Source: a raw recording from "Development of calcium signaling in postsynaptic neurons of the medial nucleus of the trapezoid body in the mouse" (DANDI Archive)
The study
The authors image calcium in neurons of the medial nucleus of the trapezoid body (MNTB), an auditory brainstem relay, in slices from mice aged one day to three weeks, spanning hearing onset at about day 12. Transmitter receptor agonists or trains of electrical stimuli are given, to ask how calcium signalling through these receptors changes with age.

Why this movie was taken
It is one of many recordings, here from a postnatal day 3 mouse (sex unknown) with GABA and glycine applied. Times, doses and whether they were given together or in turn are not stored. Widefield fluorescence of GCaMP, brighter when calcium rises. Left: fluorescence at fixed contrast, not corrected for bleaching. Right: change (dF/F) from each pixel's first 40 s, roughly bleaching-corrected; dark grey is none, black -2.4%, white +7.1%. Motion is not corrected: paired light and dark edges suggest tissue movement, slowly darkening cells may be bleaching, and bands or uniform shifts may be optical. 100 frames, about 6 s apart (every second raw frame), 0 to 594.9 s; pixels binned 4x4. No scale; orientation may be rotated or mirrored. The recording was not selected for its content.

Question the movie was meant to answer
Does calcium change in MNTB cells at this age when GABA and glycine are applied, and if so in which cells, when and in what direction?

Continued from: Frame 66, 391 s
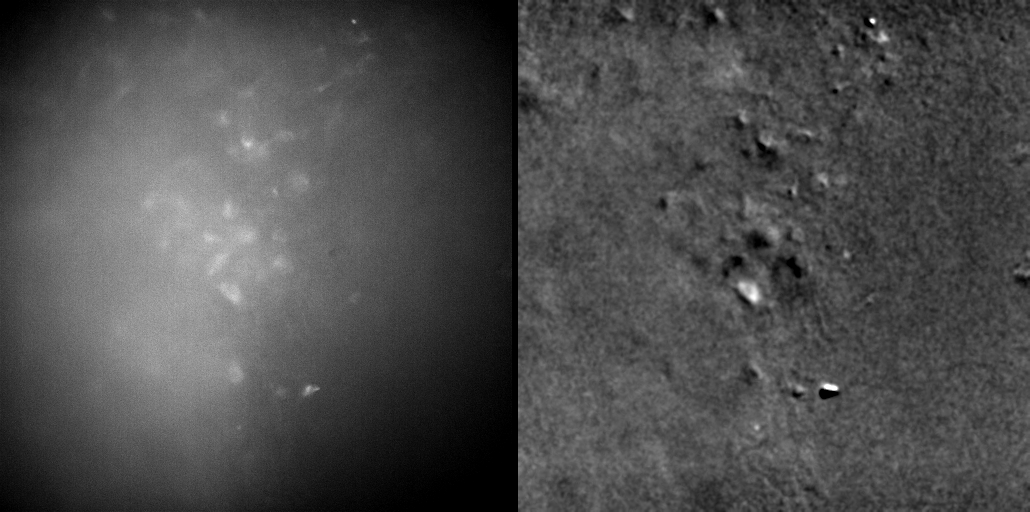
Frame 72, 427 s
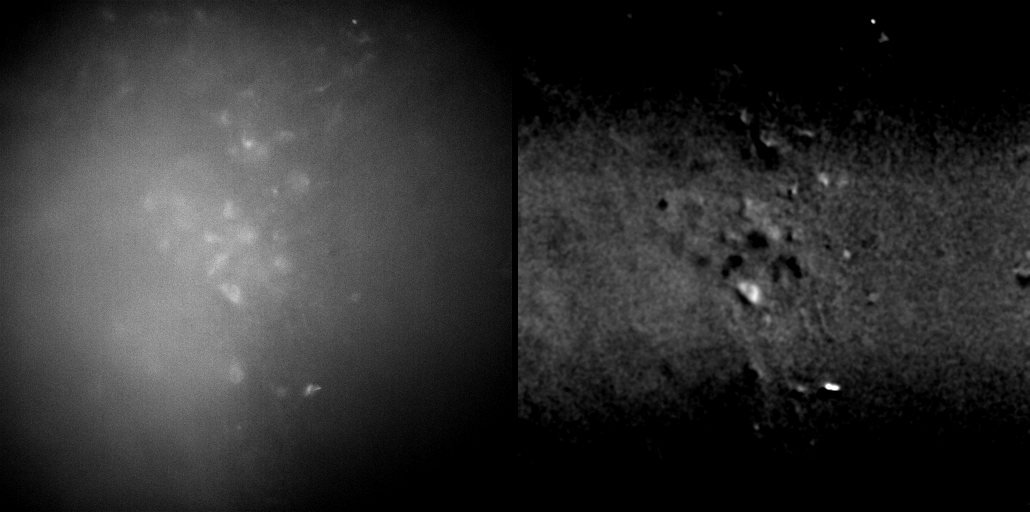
The lower deep cell at the cluster's side probably regains its calcium. Its GCaMP signal holds low through 415 s, then rises by about 1% at 421 s, back to its earlier upper level. This low period lasted about 72 s, close to the 66 s of its first, so the cell again spends around a minute in its low state. Resumed firing could restore calcium here. The dark arc that remains belongs to an in-focus neighbour that has been fading slowly, so the cell's recovery is not partial.

The upper-margin source also falls at 403 s and returns by 415 s, without any change in the cells beside the bright neuron. Drug washout would be expected to release several cells together, so these separate events do not support ending GABA or glycine inhibition.

The bright neuron keeps its raised GCaMP signal. The abrupt darkening of both field margins at 427 s covers cell-free tissue and is probably optical; it hides marginal cells again. Before it, those cells were readable and showed no shared calcium rise, so depolarizing drug action remains unsupported.

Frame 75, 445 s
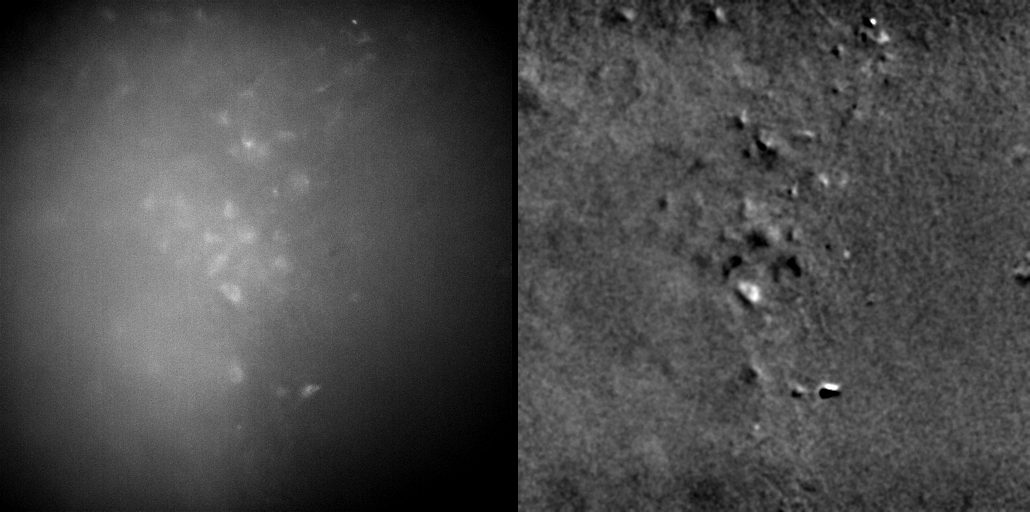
The MNTB neurons of the cluster stay in the state they held at 427 s, with no shared calcium rise or fall. The neuron at the cluster's lower edge keeps its raised GCaMP signal, still with a thin dark margin on one flank. The two deep cells beside it stay at their upper level, while the slow-fading patches on in-focus neighbours hold their shape.

One deep source does change: the diffuse one near the upper margin falls from its raised level at 439 s and stays low at 445 s, after the bands lift. Calcium has probably dropped there again. Its neighbours and the side cells do not follow, so the source appears to be acting on its own, and population inhibition by GABA or glycine is not supported.

The marginal darkening lifts, returns and lifts again around this otherwise unchanged pattern, which further supports an optical cause. Marginal cells, readable again at 445 s, show mainly movement edges, so depolarizing drug action remains unsupported.

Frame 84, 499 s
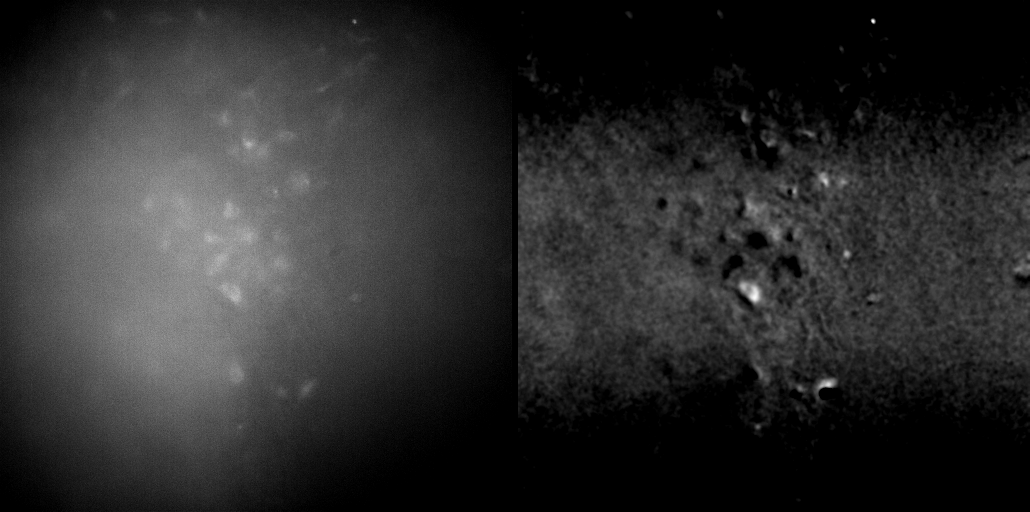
The MNTB neurons still show no shared calcium rise, so depolarizing GABA or glycine action remains unsupported. The neuron at the cluster's lower edge has now held its raised GCaMP signal for over five minutes, which makes a drug-evoked transient very unlikely and fits chronically raised calcium in one cell, with slight sharpening of its outline.

The deep source near the upper margin stays low for about a minute and regains its raised level at 499 s. The outlying patch falls at 493 s. The two deep cells beside the bright neuron do not switch, so each source still follows its own timing.

Several patches on in-focus neighbours slowly deepen, most clearly above the bright neuron and in a small spot at the cluster's far side. Slowly falling resting calcium is possible, but bleaching or drift explains such gradual loss without inhibition.

The small isolated body below the cluster dims at 463 s as it swings and blurs. The cluster does not move with it, so it seems loosely attached and says little about the rest of the slice. The straight-edged marginal darkening at 499 s is probably optical and again hides marginal cells.

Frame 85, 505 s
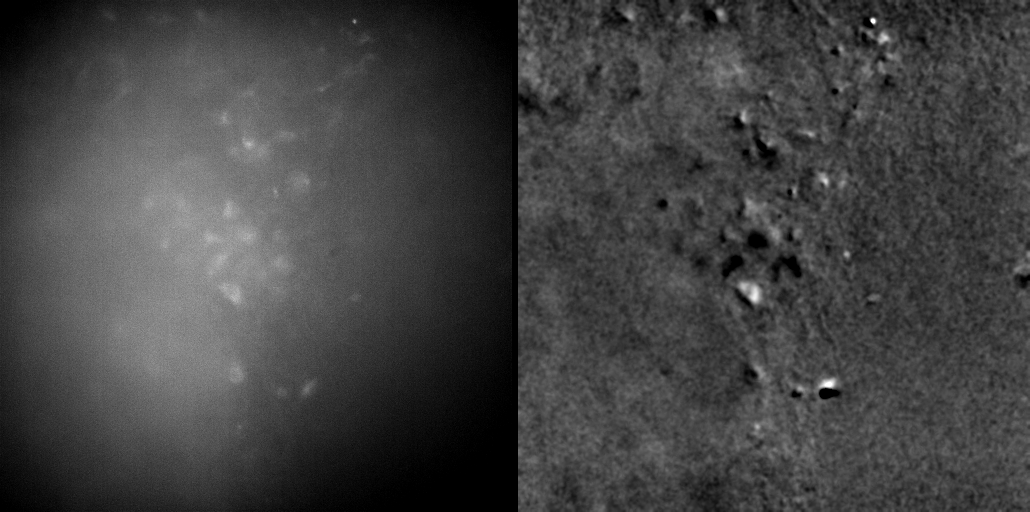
The MNTB neurons keep the local pattern they had at 499 s, with no shared calcium rise or fall as the marginal darkening clears within one 6 s step. The neuron at the cluster's lower edge keeps its raised GCaMP signal and dark flank, and the deep cells and fading patches around it hold their level. A calcium change across the whole population would be expected to alter these cells too, so the clearing is probably optical and not release from GABA or glycine inhibition.

Marginal cells are readable again and show mostly paired light and dark edges. The faint diffuse lightening near the upper margin is the deep source that regained its raised level at 499 s; it has occupied this level repeatedly since 84-90 s, so it is a recurring state and not a new response. The outlying patch is still low.

The isolated body below the cluster shows a clear light-dark pair because it has swung and shifted on its own while the cluster stayed still. Depolarizing drug action remains unsupported.

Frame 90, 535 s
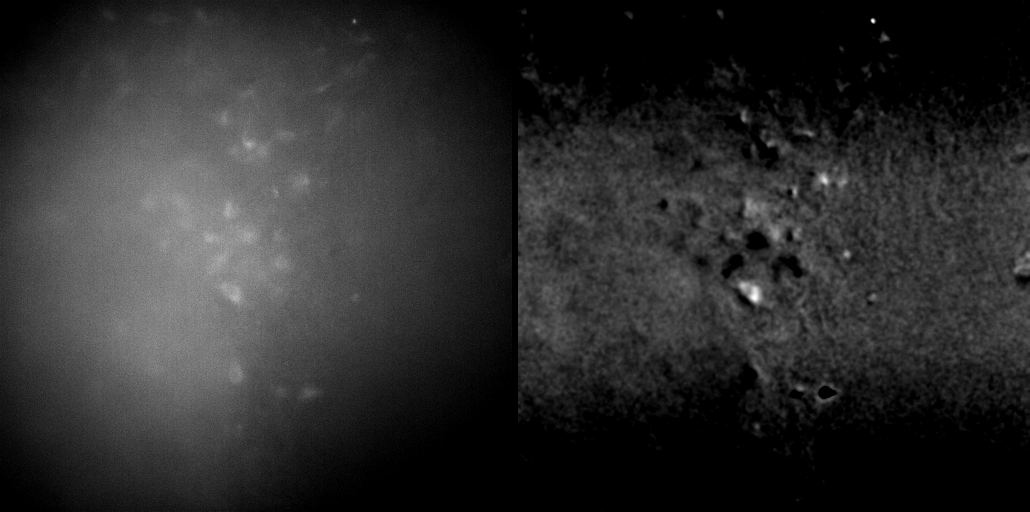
The MNTB neurons of the central cluster hold their local pattern, with no shared calcium rise or fall. The neuron at the cluster's lower edge keeps its raised GCaMP signal, and the deep cells beside it stay at their upper level, so depolarizing GABA or glycine action remains unsupported.

The deep source near the upper margin stays at its raised level whenever it can be read, up to 529 s. Steady calcium in an active out-of-focus cell would look like this, and the absence of further growth argues against a developing response. The outlying patch has returned to its upper level by 511 s.

The isolated body below the cluster changes between 505 and 517 s from a light-dark pair to a dark centre with a light rim as it swings back, shifts and blurs. The nearby cells and the cluster do not make these movements, so the change is the body's own motion and not a calcium signal or a focus shift of the slice. The straight-edged marginal darkening at 511 and 535 s is probably optical and hides marginal cells again.

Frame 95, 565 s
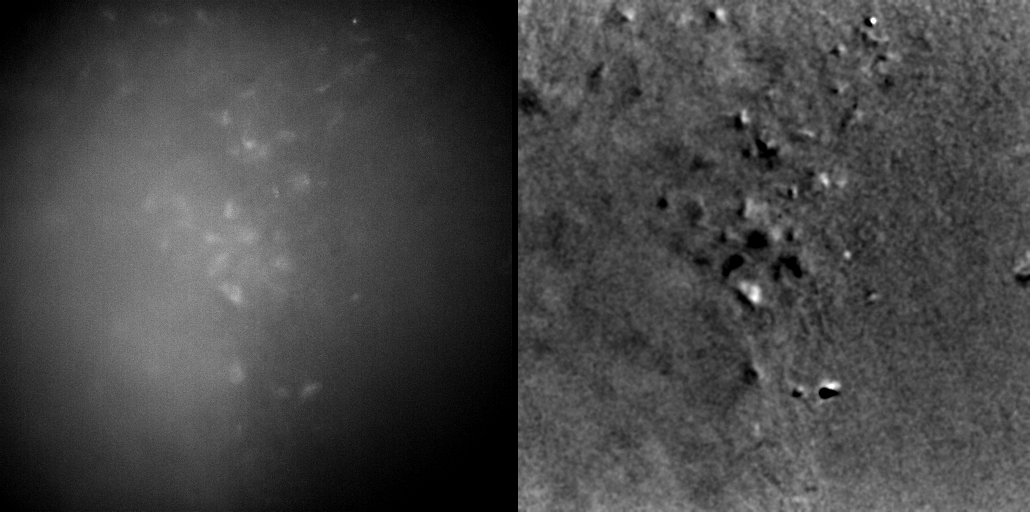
The MNTB neurons of the central cluster again hold their local pattern, with no shared calcium rise or fall. The neuron at the lower edge has now kept its raised GCaMP signal for nearly seven minutes, and the two deep cells beside it stay at their upper level, their longest such period since the first falls. Firing that continues without a pause could maintain it. The patches on in-focus neighbours fade only slowly, as bleaching or drift would produce.

Elsewhere switching continues. The outlying patch is low again from about 541 to 559 s and recovers by 565 s. The upper-margin source dips for a single time point at 559 s. Neither change spreads, so the events still look local.

The isolated body below the cluster alternates between a dark centre with a light rim and a light-dark pair because it moves on its own. The marginal darkening comes and goes without altering the cluster, so it is probably optical. When uncovered at 553 and 565 s, marginal cells show mainly movement edges. Depolarizing GABA or glycine action remains unsupported.

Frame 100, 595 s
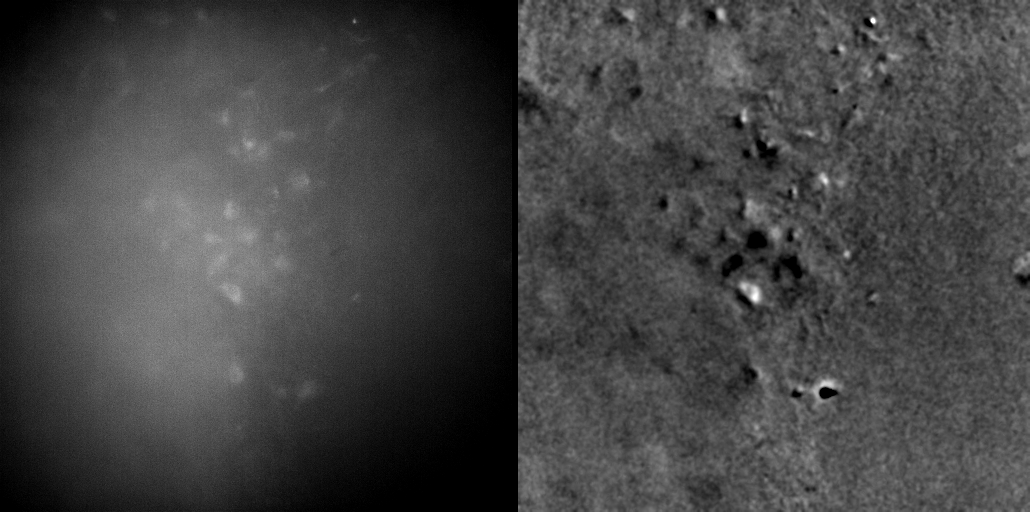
The lower deep cell beside the bright neuron probably loses calcium for a third time as the recording ends. Its GCaMP signal falls by nearly 1% at 583 s, in one step and to about its earlier low level, and stays down to 595 s, while the upper cell keeps its level. Such repeated switching fits a cell that pauses and resumes firing.

The in-focus MNTB neurons end without a shared calcium rise or fall. The neuron at the cluster's lower edge holds its raised GCaMP signal. The isolated body below the cluster still shifts on its own. After the probably optical marginal darkening at 571 s clears, marginal cells stay readable to the end and show no common response. A faint dark ring near the upper margin, already present minutes earlier, persists and is too weak to call a calcium change.

Over ten minutes, then, depolarizing GABA or glycine action gains no support at this age in this slice. Chloride currents may be shunting or subthreshold, but failed delivery or transients shorter than the 6 s sampling would look the same. The staggered silencing of a few deep cells does not demonstrate inhibition either.

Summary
MNTB principal neurons receive calyx of Held excitation and GABA/glycine input through chloride channels. In immature neurons with high chloride, opening these channels can depolarize the cell and admit calcium; otherwise it shunts or inhibits. Here the in-focus neurons showed no shared GCaMP rise or fall over 595 s. One neuron at the cluster's lower edge brightened slowly from about 78 to 150 s, by about 3%, then stayed raised to the end. Several blurred, deeper sources switched between two levels within single 6 s steps. Of two beside the bright neuron, the upper was low at 150-216 and 276-294 s, the lower at 162-228, 349-421 and from 583 s. An upper-cluster source was low at 48-216 s; one near the upper margin and an outlying patch switched repeatedly. These steps were about 1-2% of the local light, had no opposite rim and occurred without matching movement, so they are probably calcium changes in cells below focus. Patches on in-focus neighbours faded slowly, as bleaching or drift would produce. The slice drifted sideways; the isolated body below the cluster moved separately. Broad dark bands crossed cell-free tissue and were probably optical.

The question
The movie answers only partly. It shows no sustained, coordinated calcium rise in the in-focus cells when GABA and glycine were applied: the cluster and uncovered marginal cells lack one at 282, 445 and 595 s. One neuron increased slowly and alone. A few deep cells fell and recovered, and these events bunched: four sources fell between 150 and 168 s and four rose between 210 and 228 s. This could mean silencing and release, but the bunching was only marginally beyond what independently switching sources would give, one source had fallen at 48 s, and later switches were staggered. Application times and doses are unknown, dark bands hid marginal cells intermittently, and 6 s sampling could miss brief transients. The movie therefore does not establish whether chloride currents were depolarizing, shunting or inhibitory, or even that the drugs arrived.

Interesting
1. Deep sources switched between two fixed levels, some holding the low one for about a minute. Cells stopping and restarting firing would do this, although glia are possible. Confidence is high that the steps are real and moderate that they report calcium; a similar source switches in a day 7 recording. Pair faster imaging at their depth with cell-attached recording, then apply tetrodotoxin.

2. One neuron raised its GCaMP signal slowly and kept it for over seven minutes. It could be calcium-loaded through stress or sustained activity. Confidence is moderate: it gained light without losing its halo while neighbours kept their contrast, and solitary slow rises also occur in another day 3 recording. Image with a calcium-insensitive red marker and a viability dye.

3. The falls and recoveries near 150 and 220 s might mark drug arrival and removal. Confidence is low. Record application times and repeat with GABA-A and glycine receptor blockers, ending with high potassium to confirm that the in-focus neurons and GCaMP can respond.

